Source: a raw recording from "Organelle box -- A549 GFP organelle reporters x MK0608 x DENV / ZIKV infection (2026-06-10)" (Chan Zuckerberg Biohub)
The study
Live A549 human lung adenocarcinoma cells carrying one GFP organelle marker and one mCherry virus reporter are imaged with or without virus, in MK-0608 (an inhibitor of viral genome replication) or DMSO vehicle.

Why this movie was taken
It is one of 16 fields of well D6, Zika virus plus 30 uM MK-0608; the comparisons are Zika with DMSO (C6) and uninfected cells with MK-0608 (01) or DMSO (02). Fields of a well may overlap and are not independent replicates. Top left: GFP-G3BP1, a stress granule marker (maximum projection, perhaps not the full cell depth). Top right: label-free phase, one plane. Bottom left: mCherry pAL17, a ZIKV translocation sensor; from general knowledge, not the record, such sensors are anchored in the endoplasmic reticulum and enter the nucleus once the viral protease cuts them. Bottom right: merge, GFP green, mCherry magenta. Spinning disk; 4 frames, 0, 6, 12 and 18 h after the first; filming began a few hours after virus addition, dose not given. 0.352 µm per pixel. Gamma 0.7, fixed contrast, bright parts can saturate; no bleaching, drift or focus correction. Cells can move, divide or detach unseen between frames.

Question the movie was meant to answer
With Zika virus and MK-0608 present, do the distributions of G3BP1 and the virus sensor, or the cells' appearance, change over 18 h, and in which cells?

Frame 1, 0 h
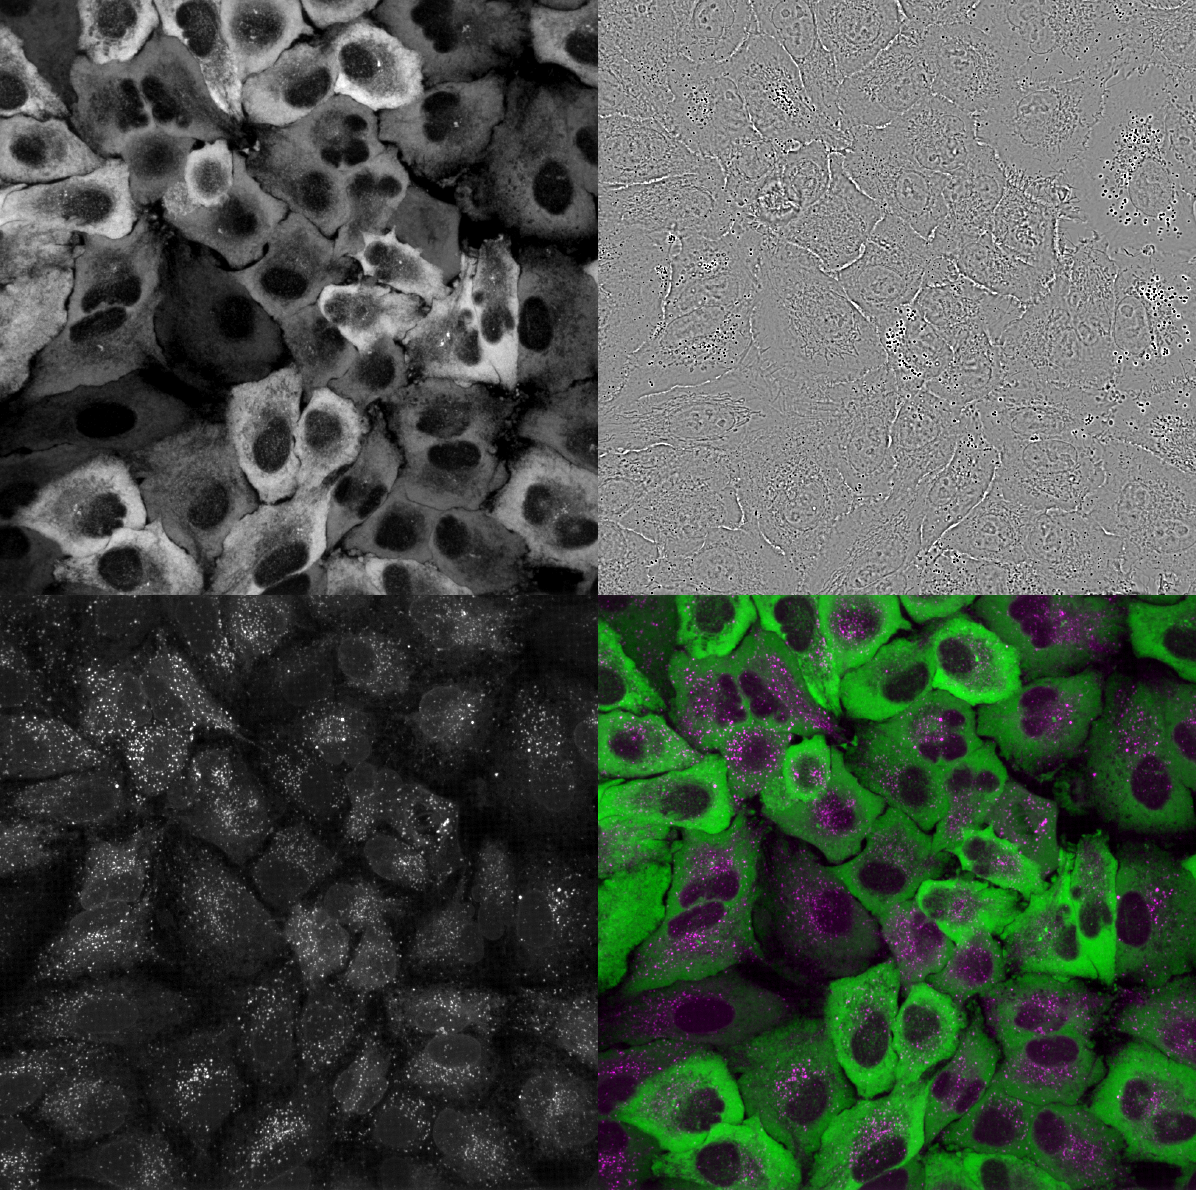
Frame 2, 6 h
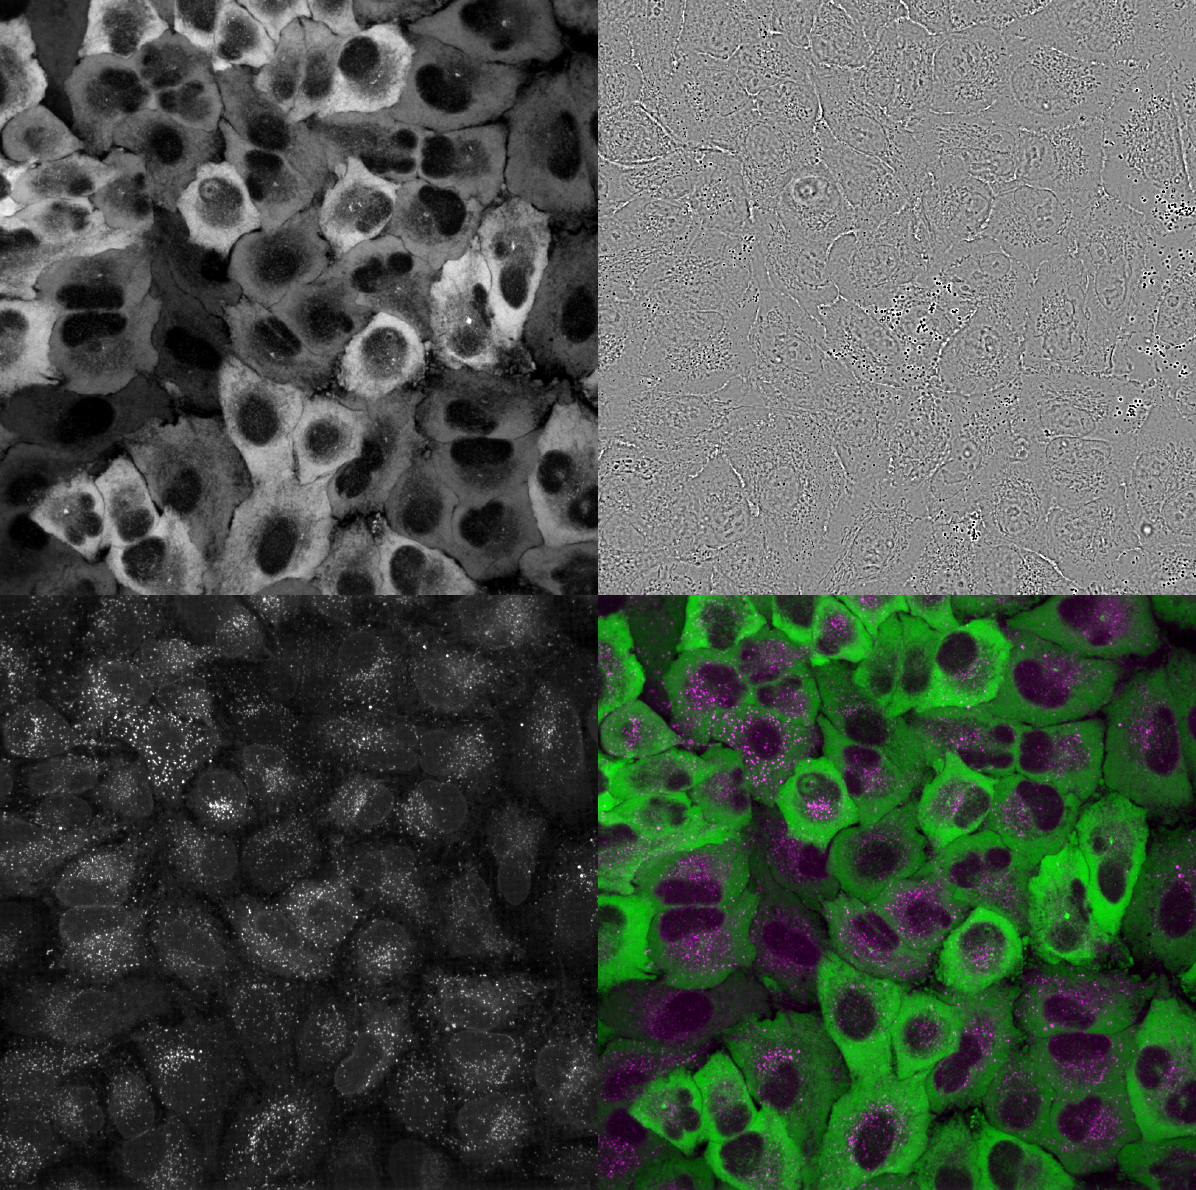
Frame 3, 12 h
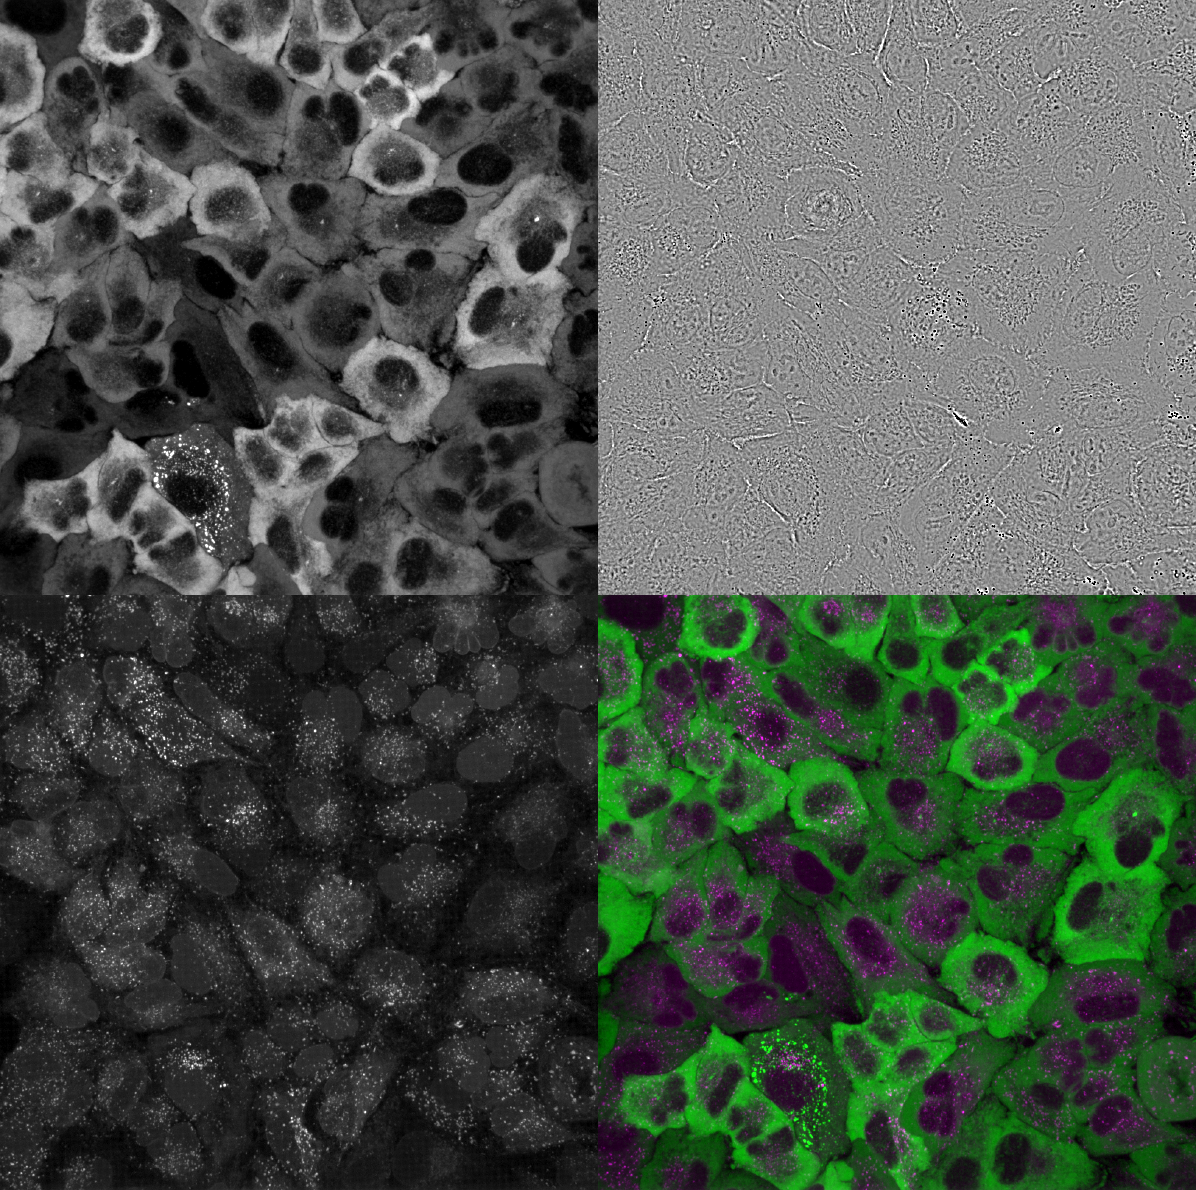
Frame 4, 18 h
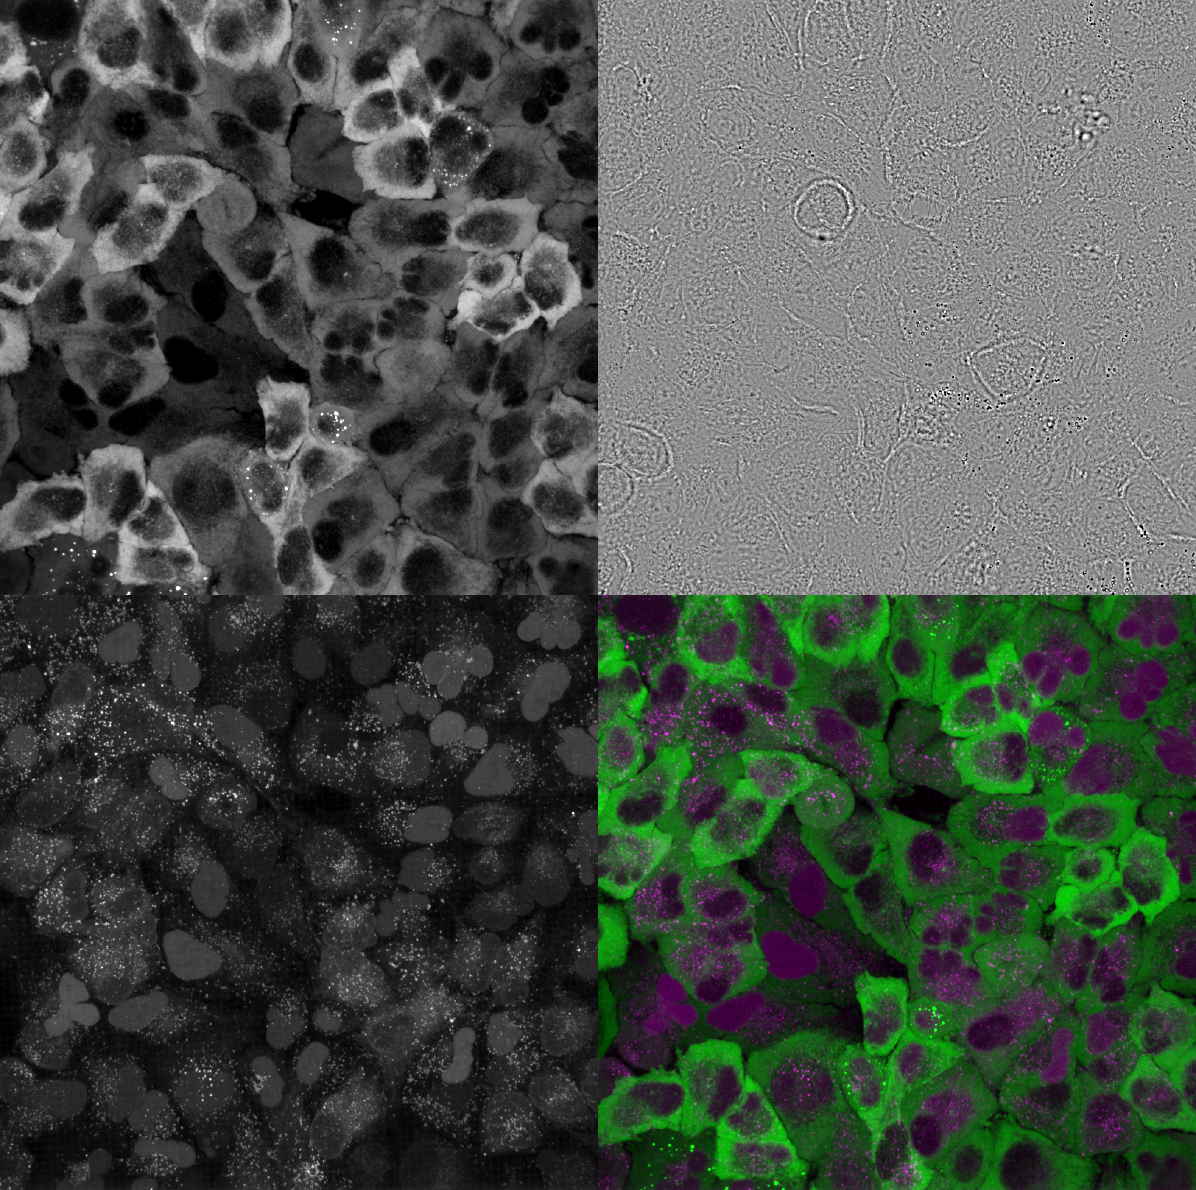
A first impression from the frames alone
A strong G3BP1 condensate response that probably appears and resolves within two imaging intervals. Seen: a smooth cell at 6 h is probably the one carrying dozens of perinuclear condensates at 12 h. A large smooth cell lies beside the same bright neighbours at 18 h. Its nuclear sensor is slightly higher than before (about 1.8 times cytoplasm at 12 h). Known: stress granules can dissolve when eIF2α is dephosphorylated, and oscillate in some infections. Inference: partial suppression of replication by MK-0608 could turn a lasting stress response into a pulse, so single-time counts would underestimate how many cells ever respond. Identity across a 6 h gap is not proven.

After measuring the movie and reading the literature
Zika-exposed cells can probably clear stress granules again
In a Zika-exposed well treated with a replication blocker, what is probably one cell is full of about 90 stress-granule-like spots at 12 hours and free of them at 18 hours, but a cell without the drug behaves alike, so the drug is not shown to cause the clearing.

Cell identity across 6 h cannot be tested directly here, and no tracked granule lifetimes exist for either arm. Within that limit the sequence is real: a moderately G3BP1-expressing site is smooth at 0 and 6 h, carries about 89 condensates at 12 h, and is smooth at 18 h, at three thresholds. Diffuse cytoplasmic GFP dips at 12 h and recovers, as reversible condensation predicts. The maximum projection could hide granules outside its depth, but neighbouring granules are sharp at 18 h and the diffuse pool has returned.

It is probably the same cell, because the slot between bright groups is unchanged. The evidence is mixed. Its mCherry puncta cluster is present throughout but not distinctive (73rd-90th percentile of the field), the outlined GFP total falls, and the dark nuclear disc roughly doubles at 18 h. I put replacement at about 30%.

The behaviour has 3 probable cases. One D6_9 cell with drug goes from 37 granules to 1, and one DMSO cell from 23 to 0, each with a cell still in place. Not every loss is clearing: a second D6_9 cell was blebbed and then gone, and in DMSO granular cells at two sites vanished between 12 and 18 h, one site leaving a vacuolated cell. No clusters of 10 or more granules occur in 8 uninfected frames.

The reader's idea that MK-0608 turns a lasting response into a pulse is therefore weak. In 10 of 12 DMSO discs at least half the granule count remained from 12 to 18 h, but inspection showed that neighbours refill discs, so this overcounts, and the treated comparison is 1 cell. Sensor translocation also lags in the drug wells by eye, so equal clock time is not equal infection stage. The 3 clearers had weak nuclear sensor when granular, below 13 hand-placed DMSO nuclei at 12 h. Early reversible and later durable phases would explain this, but a DMSO cell granular from 6 to 18 h and a partly clearing weak-sensor site do not fit neatly.

Mechanism is untested: G3BP1 alone does not prove stress granules, and eIF2α dephosphorylation is inference. No paper accompanies the record. Reversible granules are known in HCV with interferon and, sporadically, in dengue-infected Huh7; the primary paper was not readable. What remains is a probable single-cell Zika case in A549, in both arms of a dataset with one well per condition. If the cases hold, single-time counts would miss some responders with or without drug.

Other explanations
1. MK-0608 turns a lasting response into a pulse. About 10%. FOR: from 12 to 18 h, 10 of 12 DMSO discs keep at least half their count, against 6/89 for the treated cell. AGAINST: the discs are not tracked cells and overcount persistence: at (54,284) the granular cell is gone and a vacuolated one is there, with neighbours filling the disc; at (304,134) two granular cells are gone. The treated 12-18 h sample is 1 cell, 1 well; a DMSO cell also clears from 6 to 12 h. Required test (tracked lifetimes in both arms) cannot be run on 6 h frames.
2. Infection stage: early episodes resolve, later ones last. About 25%, compatible with the best explanation. FOR: nuclear sensor when granular was 0.071, 0.040 and 0.052 in the 3 clearers, against 0.081-0.244 in 13 hand-placed DMSO nuclei at 12 h. AGAINST: time and stage are confounded; not all 13 lasted (one near (550,140) is uncertain); a DMSO cell near (545,550) stays granular from 6 to 18 h, its sensor reading (0.136, then 0.081) contaminated by puncta at 6 h; DMSO site (45,283) went 33 to 12, not 0, with nuclei at only 0.056-0.073.
3. Cell replacement or loss. About 30% for this cell. FOR: identity measurements above; a D6_9 cell (516,158) blebbed at 6 h and gone at 12 h, and DMSO sites above, show granular cells do disappear. AGAINST: matching slot; the granular cell at (65,567) at 18 h would need about 160 px (56 µm) past a bright group.
4. Projection, focus or saturation. About 5-10%. The maximum projection may omit part of a rounded cell; the recovered diffuse pool and sharp neighbours argue against, not exclude.
5. Other G3BP1 bodies, for example RNase L-dependent bodies: inseparable with this marker.

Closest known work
NEAREST OPENED: PMC5225315 says dengue induced 'few sporadically oscillating SGs' in Huh7 in the authors' earlier work; in its own fixed cells no granules are detectable with DENV or WNV, and a caption names SG-like foci in ZIKV-infected Huh7. Same: rare reversible granules in flavivirus infection. Left as new: a probable live single-cell case with Zika in A549, in both arms.
PMC4996823 (opened): reviews repeated granule assembly/disassembly in interferon-treated, HCV-infected Huh7, with GADD34 reversing eIF2α phosphorylation. Differs: virus, cell, interferon.
PMC3873964 (Ruggieri 2012, the primary source): could not be opened.
PMC6613768 (opened): about 10% of ZIKV-infected Huh7 have TIA-1 foci at 24 h, fixed. Differs: one time point.
PMC13497286 (opened): G3BP1-GFP every 10 min; MHV and SFV granules dissolve as infection proceeds. Same method and reversibility; other viruses.
Abstracts only: PMC11236161 (ZIKV NS2B-PP1α dephosphorylates eIF2α), PMC8857493 (flavivirus VCP-NPL4 disassembles granules), PMC4862633 (the same polymerase inhibitor blocks ZIKV); a possible mechanism and the drug, no lifetimes in the abstracts.

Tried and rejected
Puncta cluster as a decisive cell fingerprint (rejected). Disc retention of 10 of 12 as proof of DMSO persistence (weakened). Both D6_9 granular cells as pulses (rejected for one). Drug as a required cause (rejected by 1 DMSO cell, a check, identity probable). Migration to (65,567) (unlikely). Nucleus/cytoplasm ratio at 12 h as evidence of infection (weak). Focus and saturation as the main cause. Spot clusters under 10 also occur in uninfected fields, so they were not used, except one DMSO cell near (524,511) at 6 h, n=7, followed by eye.

